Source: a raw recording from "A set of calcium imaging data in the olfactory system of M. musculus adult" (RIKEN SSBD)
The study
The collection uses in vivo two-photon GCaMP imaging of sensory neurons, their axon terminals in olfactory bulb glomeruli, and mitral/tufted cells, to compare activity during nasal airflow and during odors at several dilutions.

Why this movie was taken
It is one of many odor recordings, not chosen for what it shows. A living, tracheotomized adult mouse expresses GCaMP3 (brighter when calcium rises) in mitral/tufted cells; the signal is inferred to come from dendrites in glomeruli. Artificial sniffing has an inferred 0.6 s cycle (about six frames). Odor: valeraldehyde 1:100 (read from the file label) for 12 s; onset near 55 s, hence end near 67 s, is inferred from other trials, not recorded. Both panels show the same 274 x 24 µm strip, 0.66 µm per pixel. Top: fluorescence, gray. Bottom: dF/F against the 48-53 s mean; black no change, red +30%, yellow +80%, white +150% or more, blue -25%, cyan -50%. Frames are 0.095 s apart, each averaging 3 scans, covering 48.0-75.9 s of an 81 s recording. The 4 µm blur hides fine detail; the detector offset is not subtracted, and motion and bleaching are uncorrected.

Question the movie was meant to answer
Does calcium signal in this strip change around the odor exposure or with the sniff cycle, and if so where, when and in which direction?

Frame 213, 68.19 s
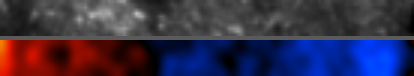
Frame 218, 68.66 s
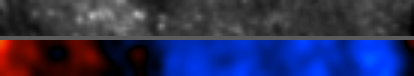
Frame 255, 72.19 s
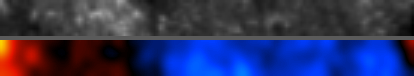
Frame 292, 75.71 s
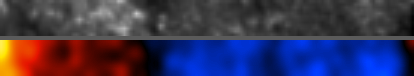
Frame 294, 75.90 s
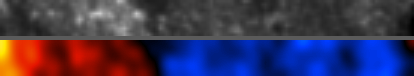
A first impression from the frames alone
After the presumed offset, the end group gains a sniff response that grows for 8 s instead of decaying. Seen: the end edge had no sniff pulse at rest and fell almost to baseline by 65.90 s. It jumps at about 67.62 s, near the first sniff in which the main glomerulus fails to peak, and its peaks then grow from about 55% to about 104%. The tufts beside it pulse in step, above their resting amplitude. The rest of the strip stays suppressed beyond a sharp border at the dim gap. Repeats show the same split. Inference: a simple residual-odor response should shrink as odor clears. Growth fits either progressive disinhibition or very sensitive sensory neurons leaving block or adaptation as concentration falls. The group's earliest onset and its decline during odor fit the second idea.

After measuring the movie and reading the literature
Sniff-locked signal returns and grows after odor ends
In 4 of 4 trials, when the strongest odor-driven spot stopped responding, a nearby spot that had faded almost to silence during the odor began pulsing with every sniff and grew for several seconds, and in 3 of 4 it then started to fade; traces of odor left in the nose are a likely but untested cause.

What cannot be tested comes first: there is no blank trial, lower dilution, sensory-axon movie or valve trace. The event is therefore well measured and its cause is not.

The left end of the strip is dim at rest with no measurable sniff pulse. It rises to about 130% in odor and fades to 6-11% by 66-67 s. In 4 of 4 trials it starts pulsing at the first sniff the main glomerulus misses. In this movie the peaks grow from 20% at 67.71 s to 90% at 75.42 s, and the gray panel agrees. The tufts beside it pulse in step, above rest, up to a border at 100-106 um in 4 of 4.

The repeats narrow the claim. Growth to the end of the excerpt occurs in 1 of 4; in 3 of 4 the signal rises and then falls (maximum/last peak 96/85, 99/75, 94/56%). Suppression beyond the border is milder in 3 of 4. The claimed earliest onset is a lead in 2 of 4 and a tie with the right glomerulus in 2 of 4 when a threshold relative to the peak is used.

Is the late rhythm released airflow activity, or odor response? In the tufts, odor delays the sniff peak by 0.25-0.31 cycle, and after offset it stays within 0.03 cycle of the odor phase, 4 of 4. Local contrast of tuft structures gives the same result, so scattered light does not produce it. Main and right glomeruli shift slightly the other way, so the clock did not slip. This favours continued odor drive over simple disinhibition, though the test is on neighbours, not the end group, and cannot exclude a circuit memory.

The best account is residual odor acting on an input silenced at full odor. Block and recovery from adaptation are not separated; high sensitivity is weakly supported; sensory neurons as the site are an inference. Averaging, blur and a short excerpt can shade peak size and hide the end of the course, but cannot create the onset, growth and phase. Motion, saturation and repeated frames were checked.

The nearest opened paper, PMC8059884, reports more adaptation and less sniff coupling at high concentration. The growing return after offset is what remains new relative to the passages read. The likely source paper could not be opened. All trials share one strip, so this is a reproducible event in one place, not a rule. Lower dilutions would decide: block predicts a sustained response during weak odor and little after-response.

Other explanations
1. Recovery from adaptation under residual odor, without block (0.2). For: prolonged odor reduces sensory drive in mouse glomeruli (PMC4585128). Against: recovery there takes minutes, here pulses resume within one sniff; odor and timescale differ. Not separable here from block.
2. Release from lateral inhibition when the main glomerulus stops (0.15). For: starts at its first missed peak, 4 of 4. Against: neighbours keep odor phase, 4 of 4, and the response falls again in 3 of 4 while main stays about -9 to -15%. Disinhibition of odor-phased input could contribute.
3. Post-inhibitory rebound or a circuit afterimage without odor (0.05). Against: the end group's mean stays above baseline during odor; several-second growth is slow for rebound. A persisting phase after odor does not by itself exclude a circuit afterimage.
4. Second odor or valve event at offset (0.03). Not excluded without blanks; repetition does not exclude it.
5. Off-frame second unit of different tuning (counted within the above). Early and late maps at the end agree at 0.78-0.85, 4 of 4, but the unit is cut by the frame edge.
6. Imaging artefact (below 0.02): shifts of 2 px or less, no duplicated frames or end-group gray saturation, no post-offset display clipping. Scatter into tufts: the late slope on the end trace stays 0.55-0.80 from 20 to 140 px and drops at the border, and local contrast pulses.

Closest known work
Nearest paper opened: PMC8059884, glutamate input to mitral/tufted dendrites in mice. Same: higher concentration gives more adaptation and less sniff coupling (coherence 0.86, 0.75, 0.56 over 10-fold); some responses outlast odor. Left as new: loss during strong odor followed, after offset, by a sniff-locked return that grows over seconds, with neighbours keeping the odor phase.
Others:
- PMC3578271 (opened): juxtaglomerular OFF responses that follow offset. Differs: transient, interneurons, no sniff-by-sniff growth.
- PMC4585128 (opened): 30 s odor habituates glomerular signals for minutes through reduced sensory input. Differs: tests later pulses.
- PMC9925048 (opened): locust receptor-neuron offset motifs that grow with repeated pulses. Differs: insect, inhibited during odor.
- PMC7335155 (opened): saturation and antagonism in mouse sensory axons; no offset response in passages read.
- PMC5890244, PMC9352350, PMC8474650 (opened): no such offset response in the passages returned.
- PMC13116878 (opened): airflow-driven basal glomerular activity; no post-odor response in passages read.
- Lecoq et al. 2009, PMC6666444 (cited; not openable): closest by title for adaptation at high odor.
- Patterson et al. 2013 odor afterimage: recalled, searched, not found; a lead only.

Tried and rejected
- Could not be run: lower dilution, blank, sensory-axon imaging, valve or photoionization trace.
- Went against the reading: continuous growth in only 1 of 4; earliest onset only tied in 2 of 4 at the 20% threshold; milder suppression in 3 of 4; end-group phase at rest and in odor not measurable (amplitude about 1-2%); tuft maps early and late agree only moderately (0.52-0.59 in _1, _3, _4); by local contrast, the tuft gain at columns 100-140 in _1 is small (13.8 rest, 15.2 odor, 15.6 post).
- The late tuft phase moves slightly toward the resting phase within the post period (0.02-0.05 cycle), far short of the 0.25-0.31 shift.
- Projection, averaging, excerpting: each frame averages 3 scans (0.095 s) of a 0.6 s cycle, which can lower peaks and limits onset to one frame but cannot create seconds-long growth. The 4 um blur mixes edges within the end group; the gray panel agrees. The single plane can miss z-drift; z-drift would not switch pulses on at one sniff in one territory. The excerpt ends at 75.9 s of 81 s and hides the later course, especially in _1. Percentages depend on an unsubtracted offset; shape and ratios are relied upon.
- Sniff-clock slip rejected: regions shift oppositely. An early frequency estimate (1.649 Hz) gave drifting phases and was replaced by a joint fit.
- Trial-order trend of the maximum (75.5, 74.6, 73.7, 72.5 s): n = 4, order inferred from file numbers; not used.
- Search quota ended, so block in sensory neurons was not searched further.

